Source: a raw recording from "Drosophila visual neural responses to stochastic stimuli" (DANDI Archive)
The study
The authors alter ion channel expression in single neuron types of the fly's motion-detection circuit and ask how the timing of excitatory and inhibitory inputs to the direction-selective T4 and T5 cells relates to speed tuning. Tm3 cells are excitatory inputs to T4.

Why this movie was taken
It is one of many recordings of Tm3 voltage during visual stimulation, in controls and in flies with RNAi against the channels cacophony or slowpoke. This is a control female (Tm3_ArcLD), no manipulation listed. Two-photon imaging (930 nm) of the optic lobe in a living fly; one grey panel shows ArcLight, which dims slightly on depolarisation. The stimulus during the clip is not stored; horizontal stripes or uniform flicker are probably stray stimulus light. The clip is an excerpt (raw frames 6301-7080 of 10060), 4 frames averaged, about 0.31 s per frame, 0-59.69 s on the clip's own clock, assuming 13 Hz (a header says 3 Hz, taken as an error). Smoothed 1 px, fixed contrast, seemingly already motion-corrected (black margins or jumps possible), no bleaching correction. Scale and orientation unknown. Nobody chose the clip for an event, and voltage signals may be too small to see.

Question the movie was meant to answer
How does the membrane voltage of unmanipulated Tm3 neurons behave over time during visual stimulation?

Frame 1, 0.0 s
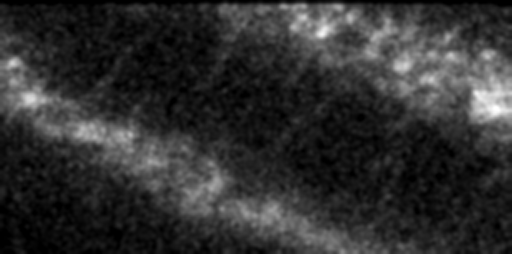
Tm3 neurons belong to the fly's ON motion pathway. From other work, each extends a columnar neurite through the medulla, with dendrites in the outer layers M1 and M5, where lamina cell L1 is a major input, and output arbors in the deep layers M9/10, where T4 dendrites lie [PMC6845231]; its axon continues to the lobula. L1 releases glutamate, which tends to inhibit its targets through the chloride channel GluClα, so brightening relieves that inhibition, Tm3 depolarizes and T4 is excited with acetylcholine. The sign inversion is not made by that synapse alone: GABA acting on Rdl channels also contributes to ON responses, and cells downstream of L1 tolerate losing GluClα individually [PMC6845231]. The timing of Tm3's signal, relative to other inputs, helps set T4's speed tuning, and the authors test whether the calcium channel cacophony and the potassium channel slowpoke shape it. This control shows the unmanipulated voltage.

Here the Tm3 membranes form two layers: a compact, nearly continuous band and a broader, clumpier one. Faint thin processes cross the dark gap roughly at right angles, as expected of columnar neurites, so the layers are probably the deep and outer medulla arbors, respectively, though orientation is unknown. Bright clumps are probably dense arbors or varicosities; the straight-edged brightest patch is harder to identify and could be partly a registration effect.

ArcLight brightness in one frame mixes expression, membrane density and voltage, so it cannot show whether these cells are resting or depolarized. Depolarization would appear as small dimming within a layer, and the 0.31 s averaging will blunt fast responses.

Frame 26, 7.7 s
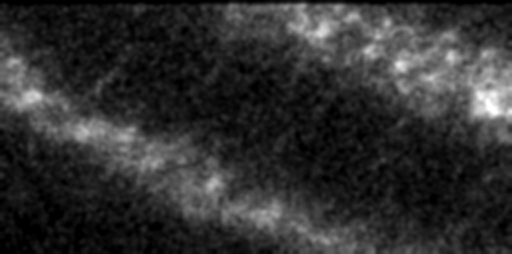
The Tm3 neurons show no sustained voltage event over these 7.7 s: neither arbor layer dims or brightens in a way that lasts, and each varies by only about 1-2% (SD) from one 0.31 s average to the next. That does not mean the cells are silent. In other work, Tm3 answers a brightness step with a largely transient response [PMC12672718], and ArcLight reports graded signals as small changes. Brief responses, or columns driven at different moments, could therefore cancel or blur.

Single varicosities in the clumpier layer look sharper or fainter from moment to moment, and one that fades near 6.5 s is bright again by 7.7 s. The columnar neurites between the layers also come and go. Photon noise is the simplest explanation, since the varicosities fluctuate no more than evenly labelled membrane of similar brightness and a very fine neurite holds little ArcLight.

The straight-edged bright patch keeps its place beside the same arbors throughout, which makes a momentary registration error less likely, though its identity remains unclear.

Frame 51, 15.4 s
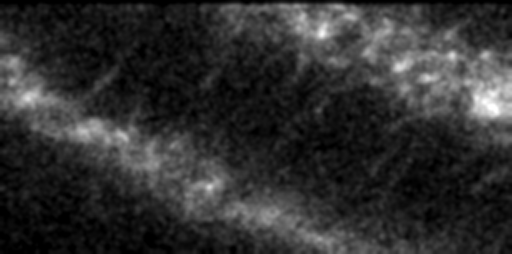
Tm3 neurons show no sustained shared voltage change from 7.7 to 15.4 s, but both arbor layers dim together for a single 0.31 s average at 8.3 s, by roughly 3-4%, and recover by 8.6 s. A brief population depolarization would dim ArcLight in this way. However, the dimming also reaches the bright patch, and nothing here separates voltage from a momentary change in excitation light or focus, so it cannot be assigned. A large depolarization held for seconds would have dimmed both layers and looks unlikely. From other work, Tm3 receptive fields span several columns [PMC12672718], so patterned stimuli can drive different cells at different times.

Varicosities in the clumpier layer flicker: one is weak at 10.2-10.5 s, bright at 10.8 s and strong again at 14.2 s, while the arbor around it does not clearly dim. Such quick, unshared changes are what photon noise would give.

The columnar neurites fade and return at the same places, notably two parallel ones that are clear at 11.7 and 12.9 s. This supports reading them as stable processes joining the two layers, passing in and out of detectability, rather than structures that grow or retract.

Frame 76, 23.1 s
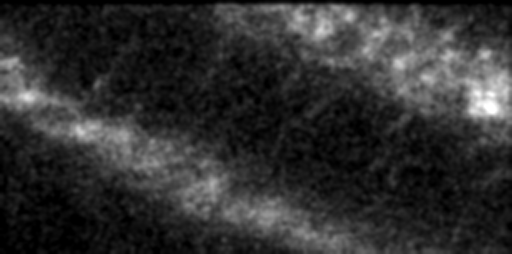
Tm3 neurons still show no sustained shared voltage change: the arbors in both layers keep the same average brightness, within about 1%, from 15.4 to 23.1 s. With no drift either, a large tonic shift in membrane potential is unlikely. That fits other work, in which Tm3 signals mainly changes in brightness, so its depolarizations are largely transient. ArcLight itself follows voltage with time constants of about 10 and 50 ms [PMC3842285], which would blunt brief responses further before averaging.

Several roughly parallel columnar neurites are visible together at 20.6 s, some reaching the clumpier layer. Such an array is expected of Tm3, whose cells repeat across the medulla's retinotopic columns. By 23.1 s some have faded to short pieces, probably through photon noise.

The straight-edged patch breaks into separate bright spots at 21.8-23.1 s and dips to about 6% below its usual level at 22.2 s, recovering by 23.1 s. The two arbor layers do not dim with it at 22.2 s. The dip is about twice the patch's ordinary frame-to-frame variation and its inner pattern varies throughout, so this is weak evidence of a local voltage response.

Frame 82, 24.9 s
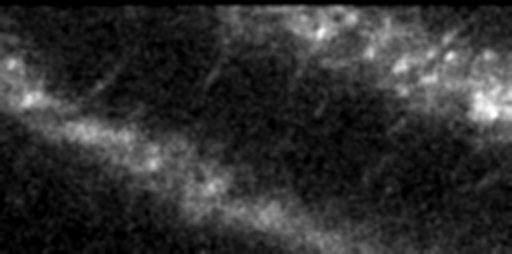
Tm3 neurons show no sustained shared voltage change between 23.1 and 24.9 s. Both arbor layers are a few percent brighter at 23.7 s than at 24.0 s, a single-average swing within their usual flicker. What changes more is detail within the clumpier layer, where varicosities are soft at 24.0 s and stand out as compact spots by 24.3-24.9 s.

ArcLight brightens on hyperpolarization, so a local voltage change has to be considered. However, the membrane between the spots does not brighten with them. Graded potentials probably spread passively through an arbor this small, so neighbouring varicosities of one cell should change together with the fine branches joining them. Sharpening of the spots alone fits photon noise better, perhaps with a very small focus shift.

The columnar neurites also fade at 24.0 s and return along the same paths: one close to the clumpier layer is clear at 23.7 s and can be followed again at 24.3 s, while its neighbour stays weak. Return in place points to stable processes near the limit of detection.

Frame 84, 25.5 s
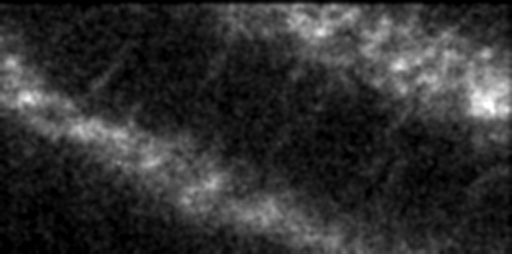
Tm3 neurons show no resolvable shared voltage change over this 0.6 s, as both arbor layers keep about the same overall brightness. In the clumpier layer, the varicosities that stood out at 24.9 s soften at 25.2 s. By 25.5 s one is compact again, while a neighbour that had been among the crispest stays diffuse.

Because ArcLight dims on depolarization, fading varicosities could in principle be active terminals. However, that neighbour loses much of its contrast with the surrounding arbor, probably more than the few percent expected from a graded Tm3 response, and the membrane around it does not clearly dim. Changes this quick and this uneven are what photon noise gives in structures only a few resolution elements wide, so they need no difference in depth or voltage.

The columnar neurites also change separately: one weakens at 25.2 s and returns along the same path by 25.5 s, while the next one along stays faint.

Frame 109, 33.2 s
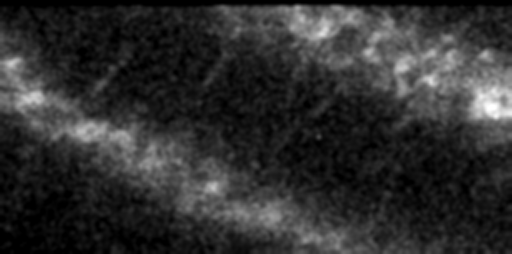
Tm3 neurons show no sustained shared voltage change from 25.5 to 33.2 s, though both arbor layers waver by 2-4% from average to average. They dip at 30.2 s, brighten by about 1-3% between 31.4 and 32.6 s, and are roughly 3-4% lower at 33.2 s than at 32.6 s. The brightening and the step down have the size a graded hyperpolarization and depolarization could produce, but excitation light or focus could do the same.

At 33.2 s, the clumpier layer looks like a mesh, with varicosities joined by curved strands around darker gaps. ArcLight sits in membrane, so the strands are probably Tm3 branches, and the gaps may hold unlabelled neurites of the many other cell types known to share each medulla column. The mesh itself keeps the same pattern when frames are pooled, so its loss in single averages is photon noise rather than remodelling.

One columnar neurite is clear where it meets the clumpier layer at 28.0-29.5 s, weakens at 30.8 s and returns at 32.0 s. By 33.2 s it is faint, while a separate, roughly parallel neurite nearer the middle of the gap stands out.

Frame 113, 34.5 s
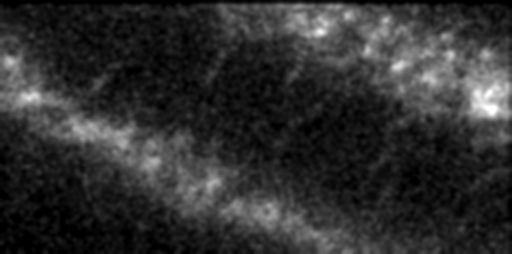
Tm3 arbors in both layers stay slightly dimmer through this 1.3 s: from 33.2 to 34.5 s they sit about 1.5-2% below their average over the preceding seconds, with no further step. ArcLight would do this if many cells depolarized a little, but the difference is close to the layers' ordinary wavering, and a small change in excitation light or focus would look alike. It is too small to call a response.

In the clumpier layer, thin strands forming a V between two varicosities are visible at 33.2 s, soft at 33.5 s, crisp at 33.8 s and mostly lost by 34.5 s. Their return along the same path supports reading them as fine Tm3 branches. The varicosities they meet remain detectable while the strands disappear, so a voltage change shared through a connected arbor is a poor explanation. Photon noise would erase the thinnest membrane first.

The columnar neurites also take turns: a mid-gap one is long and distinct at 34.2 s, while another, meeting the clumpier layer, is clearer at 33.8 and 34.5 s. These two paths are offset and roughly parallel, so they are probably neighbouring Tm3 neurites.

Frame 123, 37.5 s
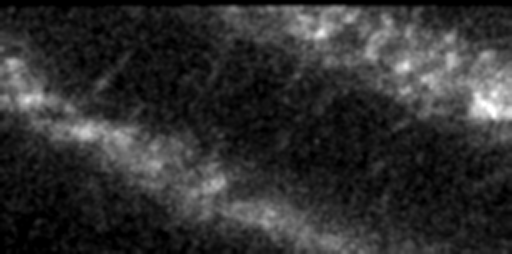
Tm3 neurons show no sustained shared voltage change from 34.5 to 37.5 s: both arbor layers brighten for one average at 35.1 s, by about 2-3%, and otherwise vary by 1-2%. If the stimulus is stochastic, as the dataset title suggests, this is probably what to expect: rapid, unpredictable contrast changes would push Tm3 voltage up and down around a mean, and 0.31 s averages would flatten much of that. Such responses are usually recovered by averaging over a whole arbor and relating the trace to the stimulus, which is not stored here, so these small waverings cannot be assigned to voltage.

In the clumpier layer, single varicosities look compact in one average and strand-like in the next, while their neighbours stay recognizable. This is within photon noise, which alters each varicosity separately.

Several columnar neurites are visible together at 36.6-36.9 s. The mid-gap one and the one meeting the clumpier layer appear offset at 36.9 s, which favours separate neighbouring Tm3 neurites over a single oblique one.

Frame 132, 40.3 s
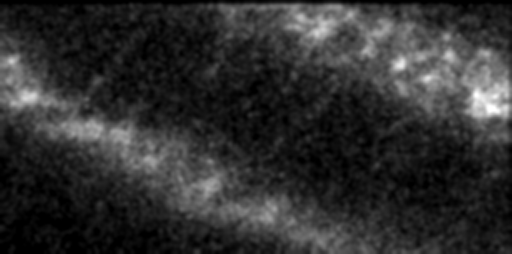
Tm3 neurons show no sustained shared voltage change from 37.5 to 40.3 s. The clumpier layer dims by about 4% at 38.8 s, while the compact band changes by only about 1%, and it has recovered by 39.7 s. Tm3 dendrites and output arbors belong to the same cells, so a graded depolarization would be expected to reach both to some degree; a dip mostly in one layer could still be local voltage, but noise or movement is at least as likely.

Detail is somewhat better than average at 38.5 s, when several parallel columnar neurites and small varicosities can be seen together, and the varicosities stand out most at 39.4 s. At 38.8 s some have faded while one of the brightest is still compact, so the structures do not all change in step. That fits photon noise acting on each separately, with at most a small shared focus change. The straight-edged patch shows curved strands inside it at 38.5 s and a different pattern at 38.8 s, so those strands do not establish what it is.

Both layers and the patch keep their places to within much less than a varicosity's width, so the brain is held steady in this interval.

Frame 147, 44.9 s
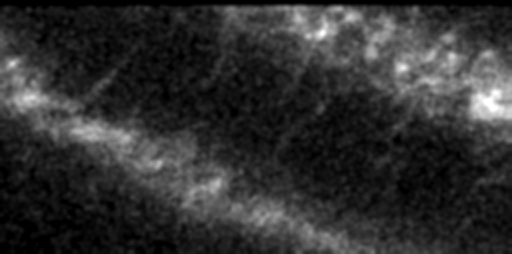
Tm3 arbors in both layers brighten together late in this interval: after a one-average dip of about 3% at 40.9 s, they rise to about 2% above their usual level from 43.1 to 44.6 s, peaking near 3% at 44.3 s, and start to fall by 44.9 s. ArcLight brightens on hyperpolarization, so Tm3 may have been slightly hyperpolarized for 1-2 s, as a darker or unchanging scene could make it. However, the bright patch and the dim gap brighten slightly as well, so a small change in excitation light or focus explains it equally well, and without the stimulus record the cause stays open.

Several columnar neurites are visible by 41.8 s and again at 44.9 s. At 44.9 s most are spaced fairly evenly across the gap, as expected of cells that repeat with the medulla columns.

In the clumpier layer, one varicosity is compact at 41.2 s, diffuse at 42.5 s, compact at 43.4 s, spread at 44.3 s and compact at 44.9 s. It is diffuse at 44.3 s just when the arbor as a whole is brightest, so its flicker does not follow the layer and is probably photon noise.

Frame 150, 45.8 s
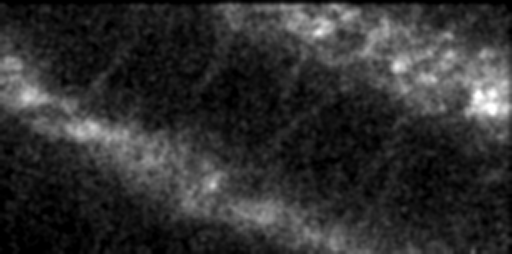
Tm3 arbors in both layers are back to about their usual brightness or 1% below it by 45.2-45.8 s, roughly 2-3% lower than at 44.3 s, so the shared brightening has ended. A return from slight hyperpolarization would look like this, but so would a return of excitation light or focus.

In the clumpier layer, the thin strand seen at 44.9 s shrinks to a short bright piece by 45.2 s, while the nearby varicosity stays recognizable, elongated at 45.2 s and compact again from 45.5 s. The thinnest membrane is again lost first, which fits photon noise better than a voltage change shared through one arbor. The columnar neurite meeting this layer is clear at 45.2 s and faint by 45.8 s, while one farther along can still be followed.

At 45.8 s the straight-edged patch resolves into several bright spots and its outline turns irregular, as the dark image margins shift. A small registration step accompanies it, so one such frame says little about the patch's anatomy; it may be densely labelled Tm3 membrane, but that remains a guess.

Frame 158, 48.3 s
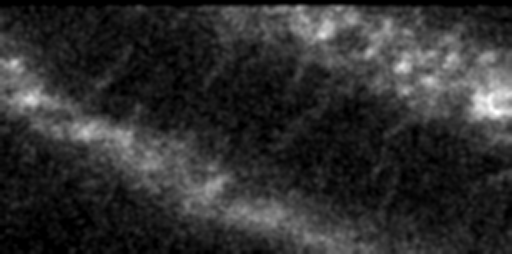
Tm3 arbors in both layers dim together by about 3% at 48.3 s, and the bright patch by about 6%, after a few averages slightly above and below their usual level from 46.2 s. A brief shared depolarization is one reading; a momentary loss of excitation light or focus is another. Nothing lasting happens to either layer before that.

In the clumpier layer, varicosities look softer at 46.8 s, compact at 47.4 s, softer at 48.0 s and partly sharp at 48.3 s. They sharpen slightly in the very average in which the layers dim, so their flicker is probably photon noise and not a local copy of the shared change.

The columnar neurites are easy to follow at 48.3 s. One leaves the clumpier layer near the bright patch, seems to bend and continues in short pieces toward the compact band, as expected of a thin process linking the two arbors, though the pieces could belong to two neighbouring neurites.

The patch shows mostly straight edges from 46.2 s. By 48.3 s its interior shows a curved strand around a darker centre; in a single average this may only be noise.

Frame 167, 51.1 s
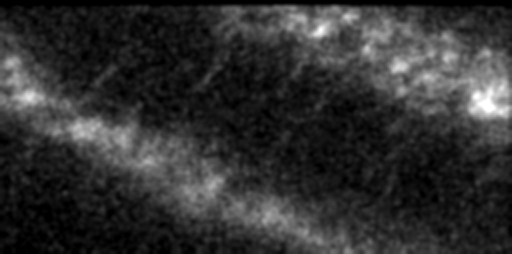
Tm3 arbors in both layers brighten near the end of this interval: at 50.8-51.1 s the compact band is about 3-4% and the clumpier layer about 2% above usual, after sitting 1-3% below it at 50.2-50.5 s. A small shared hyperpolarization would brighten ArcLight so, but excitation light or focus could do the same. Before that, neither layer changes in a way that lasts.

In the clumpier layer, one varicosity is compact at 49.2 s, diffuse by 50.2 s and compact again at 50.5 s. It recovers before the layers brighten, so its changes are probably photon noise.

The curved strand around a dark centre in the bright patch is already gone by 48.6 s, and bright spots fill the interior differently in later frames, so it gives no firm clue to the patch's anatomy.

The columnar neurites hold up better. A mid-gap one can be followed at 49.2 s and again at 50.5 s along the same oblique path, while the bent one near the patch survives only as short pieces. Reappearance in place again supports stable Tm3 processes moving in and out of detectability.

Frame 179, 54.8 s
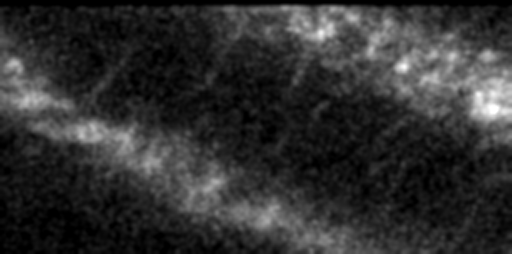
Tm3 neurons show no sustained shared voltage change from 51.1 to 54.8 s. The compact band is still about 3-4% above usual at 51.4 s and is back by 51.7 s; after that both arbor layers keep within 2-3% of their usual level, which still argues against a large, sustained depolarization.

Near one end, the compact band consists of two strands separated by a narrow dark gap, easy to see at 52.9 s and 54.2-54.8 s. The space between them is about 45% dimmer than the strands, as it has been since the clip began, so this is a standing feature of the anatomy and not a new split. The strands are probably arbors of neighbouring Tm3 cells or branches of one cell.

In the clumpier layer, one varicosity is bright and compact at 52.9 s, joins a strand by 53.5 s, softens at 54.2 s and is compact again at 54.8 s, within the earlier flicker. Several parallel columnar neurites are visible together at 54.2 s. The long mid-gap one is reduced to short pieces by 54.8 s, while the one nearest the split strands stays traceable, so detectability still varies between neurites rather than across the whole population.

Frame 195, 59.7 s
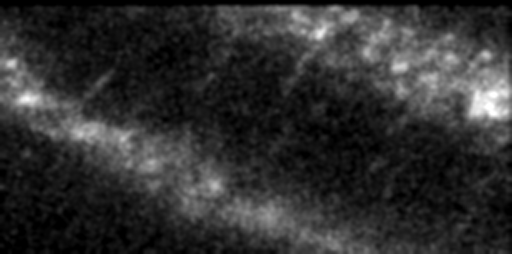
Tm3 neurons end the clip without a sustained shared voltage change: from 54.8 to 59.7 s both arbor layers keep their usual average brightness, apart from a one-average dip of about 3% at 58.5 s that is gone by 58.8 s. Over the whole minute the layers drift by less than 1%, which argues against a large, lasting shift in membrane potential, unless slow bleaching happened to offset a hyperpolarization. It does not show that these cells were unresponsive: the two layers waver together by about 1% throughout, and without the stimulus record that cannot be divided between voltage, excitation light and brain movement.

The two strands of the compact band and the gap between them persist to the end, slightly less distinct at 59.7 s only because of noise. The gap is a real space between Tm3 arbors or branches.

The columnar neurite beside those strands shortens at 56.3-57.2 s and is distinct again by 58.8 s, while the one entering the clumpier layer fades and returns by 59.7 s. Both reappear along their earlier paths, and the average contrast of each neurite stays nearly the same all minute, again supporting stable processes changing in detectability.

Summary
Tm3 neurons relay brightening through the medulla: from other work, L1 releases less inhibitory glutamate, so Tm3 depolarizes and excites T4, with GABA inhibition also contributing to the ON response [PMC6845231]. ArcLight labels two Tm3 arbor layers here, a compact band and a broader, varicose one, probably the deep and outer medulla arbors. Thin, roughly parallel processes cross the gap between them, as expected of columnar neurites.

From 0 to 59.7 s, neither layer drifts by more than about 1%, so a large, sustained depolarization of the population is unlikely. The layers do waver by about 1.5% (SD) from one 0.31 s average to the next, and about 1% is shared between them. The clearest shared changes are one-average dips of 3-4% at 8.3 and 48.3 s and a rise of about 2% from 43.1 to 44.6 s. Fine detail changes more conspicuously: varicosities soften and sharpen (24.0-25.5 s, 41.2-44.9 s), and neurites fade and return along the same paths. Each varicosity and neurite fluctuates almost independently, by the amount photon noise predicts, so noise explains this better than voltage or focus shifts. The anatomy is stable, with the pattern in both layers nearly identical between the first and second half.

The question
The movie answers the question only in part. Unmanipulated Tm3 neurons hold a steady mean ArcLight signal for a minute. In this trace, an added dimming of 3% across both layers lasting 1.2 s would nearly always stand out, and none occurs. This argues against a large, lasting shift in membrane potential, although slow bleaching could mask a hyperpolarization.

How the voltage follows the stimulus is not answered. The shared wavering could contain graded responses, but the bright patch and dim gap partly follow it, so excitation light, focus and voltage cannot be separated. Two other control clips waver by a similar amount (about 1.5-1.7%). Frames average 0.31 s, columns may respond at different times, the stimulus is not stored, and one clip gives no RNAi comparison. Arbor traces at full frame rate, aligned to the stimulus, are needed.

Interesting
The two layers brighten and dim together more than photon noise allows, most clearly at 8.3, 43.1-44.6 and 48.3 s. If this is voltage, Tm3 cells across many columns were driven together, as full-field flicker would do. I am confident of the shared change, but not of its cause. The stimulus record, or a voltage-insensitive fluorophore in the same cells, would decide.

The two arbor layers differ in texture: one is studded with varicosities, several recognizable at both 0.0 and 59.7 s, while the other is smoother and denser. This could reflect different synaptic arrangements. I am confident of the difference, but not its cause. Sparse single-cell labelling with presynaptic markers, or connectome reconstructions, would test it.

The compact band consists of two strands near one end, with a gap about 45% dimmer than the strands throughout the clip. It may lie between neighbouring Tm3 arbors or between branches of one cell. I am confident that it is real. A z-stack with multicolour labelling could separate the possibilities.

The bright, straight-edged patch stays beside the same arbors all minute; its internal spots flicker, but its average pattern is stable. It could be a dense Tm3 cluster, another labelled structure or partly an artefact; my confidence in any of these is low. A z-stack, raw unregistered frames and a neuropil counterstain would help.

